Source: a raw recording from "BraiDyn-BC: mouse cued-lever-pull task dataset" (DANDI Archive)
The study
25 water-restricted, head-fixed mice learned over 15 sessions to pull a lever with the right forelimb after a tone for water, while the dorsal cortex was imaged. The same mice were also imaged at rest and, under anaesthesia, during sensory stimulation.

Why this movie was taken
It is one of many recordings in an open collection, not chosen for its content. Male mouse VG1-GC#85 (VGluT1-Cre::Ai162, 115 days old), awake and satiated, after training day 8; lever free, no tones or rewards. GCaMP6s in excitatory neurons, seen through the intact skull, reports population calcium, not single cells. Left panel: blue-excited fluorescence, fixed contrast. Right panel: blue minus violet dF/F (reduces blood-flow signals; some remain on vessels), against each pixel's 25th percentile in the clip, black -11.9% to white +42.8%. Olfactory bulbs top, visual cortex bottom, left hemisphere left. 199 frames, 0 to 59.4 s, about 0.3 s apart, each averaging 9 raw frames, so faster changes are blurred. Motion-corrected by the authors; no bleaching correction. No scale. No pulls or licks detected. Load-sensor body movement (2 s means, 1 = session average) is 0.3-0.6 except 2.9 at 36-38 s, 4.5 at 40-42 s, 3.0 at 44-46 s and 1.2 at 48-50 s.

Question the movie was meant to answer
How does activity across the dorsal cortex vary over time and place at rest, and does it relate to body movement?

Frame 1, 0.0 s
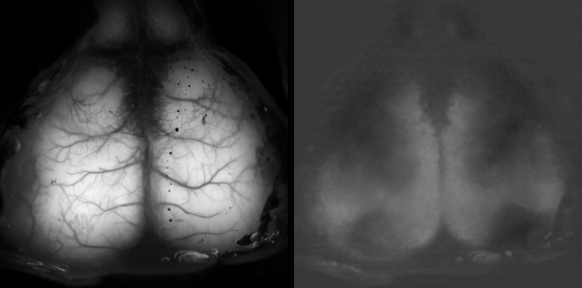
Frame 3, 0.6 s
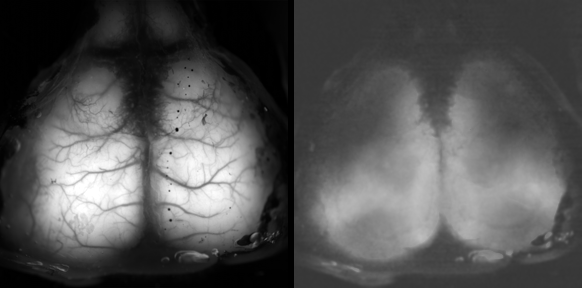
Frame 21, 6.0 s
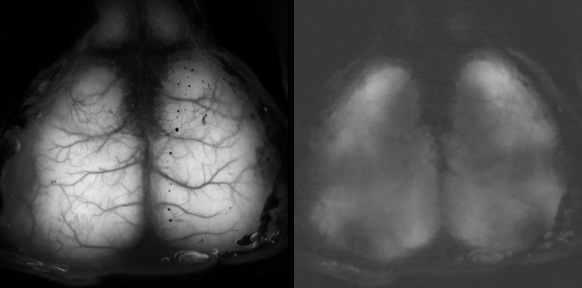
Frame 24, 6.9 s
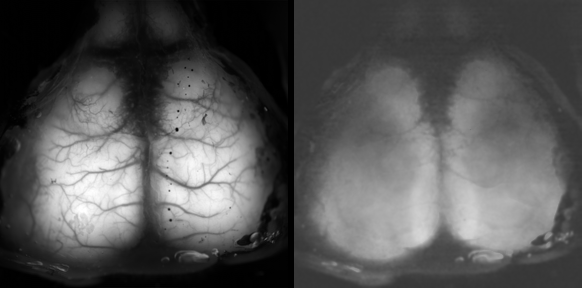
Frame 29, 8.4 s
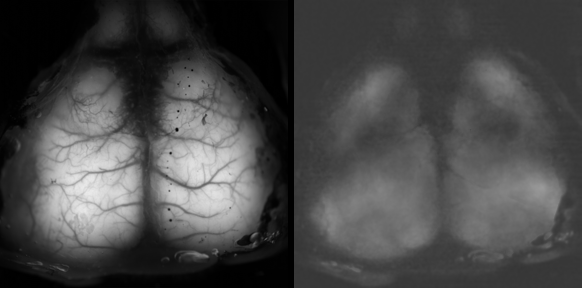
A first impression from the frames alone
Strong seesaw between posteromedial and anterolateral frontal networks in a still mouse, possibly a low-arousal state. Seen: for about 33 s the two territories take turns in matched bilateral bouts (frontal at 6.0, 9.3-9.9 and 18.6 s; posteromedial at 1.5, 11.7 and 21.9 s), with some joint activation (13.5, 25.2, 28.8 s). The earlier summary gives a correlation near -0.65 here and -0.04 to 0.19 in three other awake clips of this mouse. Established: anterolateral frontal cortex can decouple from posterior areas in prolonged low-arousal rest (PMC10592480). Inference: the seesaw may mark satiated drowsiness rather than ordinary quiet wakefulness. Competing frontal and posterior thalamocortical loops could produce it.

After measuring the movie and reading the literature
Front–back cortical seesaw, possibly a sleepy mouse
For about 28 seconds one motionless mouse's front and back cortex took turns being active, a pattern already described in sleeping and drowsy mice; whether this mouse was asleep could not be tested.

First, what could not be tested: these movies carry no EEG, EMG, pupil or whisker signal, and no second satiated rest clip was available. Sleep, drowsiness, satiety and circuit mechanism are therefore inferences from one episode in one mouse.

What is seen is firm. While the mouse sat still, anterolateral frontal cortex in both hemispheres brightened when retrosplenial and visual cortex dimmed, and the reverse, changing dominance seven times in 28 s. The correlation over frames 1-111 is -0.63, and -0.59 in blue fluorescence alone, so subtraction did not make it. Extra averaging leaves it at -0.64 to -0.65, and registration is clean. Among overlapping still 10 s windows, 12 of 15 here fall below -0.5, against 0 of 26 in the other clips. Immobility alone is not enough. The seesaw is incomplete, however: both territories are raised together in 42 of 111 frames, and it fades near 28 s, about 8 s before movement, when both fall together.

Subtracting the right panel from blue gives an estimate of the violet channel. It is lower in 0-33 s than after movement starts, by 7.9 points frontally and 11.4 posteriorly, the sign expected of more blood. A gain error could explain 2.3 and 4.6 of these points, but the difference survives when activity is matched (posterior -5.1 against +2.7), and the signal follows activity by 0.6-0.9 s. Blood volume rises strongly in head-fixed sleep and reverses on waking (PMC7758068).

The calcium pattern is known too. PMC9653484 describes NREM cortex oscillating between occipital-retrosplenial and anterolateral patterns, uncommon awake except in drowsiness. PMC10592480 reports weaker frontal-posterior decoupling in sustained rest and already suggests thalamocortical resonance or sleep-type activity.

I therefore favour sleep or a sleep transition (about 60%) over drowsy wakefulness (about 30%). Several measurements count against sleep. Frontal activity is higher early than late. The seesaw stops while violet is still low. The frontal violet range is little larger than in rec_16131091 (13.4% against 11.9%). Vessels barely exceed parenchyma. Posterior cortex surges again at 58 s, soon after movement. Bouts of 1.2-7.5 s are longer than the published events near 0.9 s, the only thing left as possibly new.

The dataset paper's passages I read do not discuss this. One practical point remains: this 'awake rest' label should be checked against the recorded eye video before use.

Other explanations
1. Drowsy or low-arousal wakefulness without sleep (about 30%). For: REM-like patterns also occur in drowsy wakefulness (PMC9653484); anterolateral cortex desynchronises from posterior cortex in sustained small-pupil rest (PMC10592480); quick return at 58 s. Against: the violet shift persists with activity matched. Not excluded.
2. Small movements such as whisking unseen by the load sensor (about 5%). For: not measurable here. Against: movement maps of this mouse differ and the bulb signal is low.
3. Haemodynamic or subtraction artefact as the source of the antiphase (about 4%). For: large violet swings, 1:1 subtraction. Against: r -0.59 in blue alone, same map in blue, violet follows activity.
4. Motion, focus or frame artefact, or pathological events (about 1%): registration and frames clean; the paper reports no aberrant short large events.

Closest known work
Nearest: PMC9653484 (opened). Same: wide-field GCaMP6s, head-fixed mice, bilateral occipital/retrosplenial against anterolateral patterns alternating in NREM, uncommon awake except when drowsy. Differs: Thy1 mice, EEG/EMG scoring, events near 0.9 s (here dominance lasts 1.2-7.5 s), opposing network called somatic sensorimotor. Left as new: only slower bouts in one unscored clip.
PMC7758068 (opened): large blood-volume rises in head-fixed sleep; only about 50% of 10-15 s rests fully awake. No cortex-wide calcium map in the passages read.
PMC10592480 (opened): frontal-posterior desynchronisation in sustained rest; already suggests thalamocortical resonances or sleep-type activity as a source. No such antiphase in the passages read.
PMC8143210 (listing only): mean pyramidal calcium falls in slow-wave sleep, which counts against NREM here.
PMC11116703 (listing only): retrosplenial activity under anaesthesia.

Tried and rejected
- Whole-clip correlation: +0.18, mixes states.
- rec_16131095 as replicate: fails in blue alone (+0.11), and its 3 still windows are +0.37 to +0.45.
- Fast variance as a sleep mark: none; 0.3 s frames blur delta.
- Template score (49% posterior-like and 12% frontal-like frames in 1-111): circular, as the template came from this clip; its 4:1 ratio matches neither the published NREM 1:1.1 nor REM 23:1.
- My earlier wording that the seesaw ended as movement began: wrong, it ended about 8 s before.
- Vessel concentration as strong evidence for blood: weak (-13.8 against -11.5).
- NREM against REM: undecidable.
- Searches for a waking antiphase report found none.

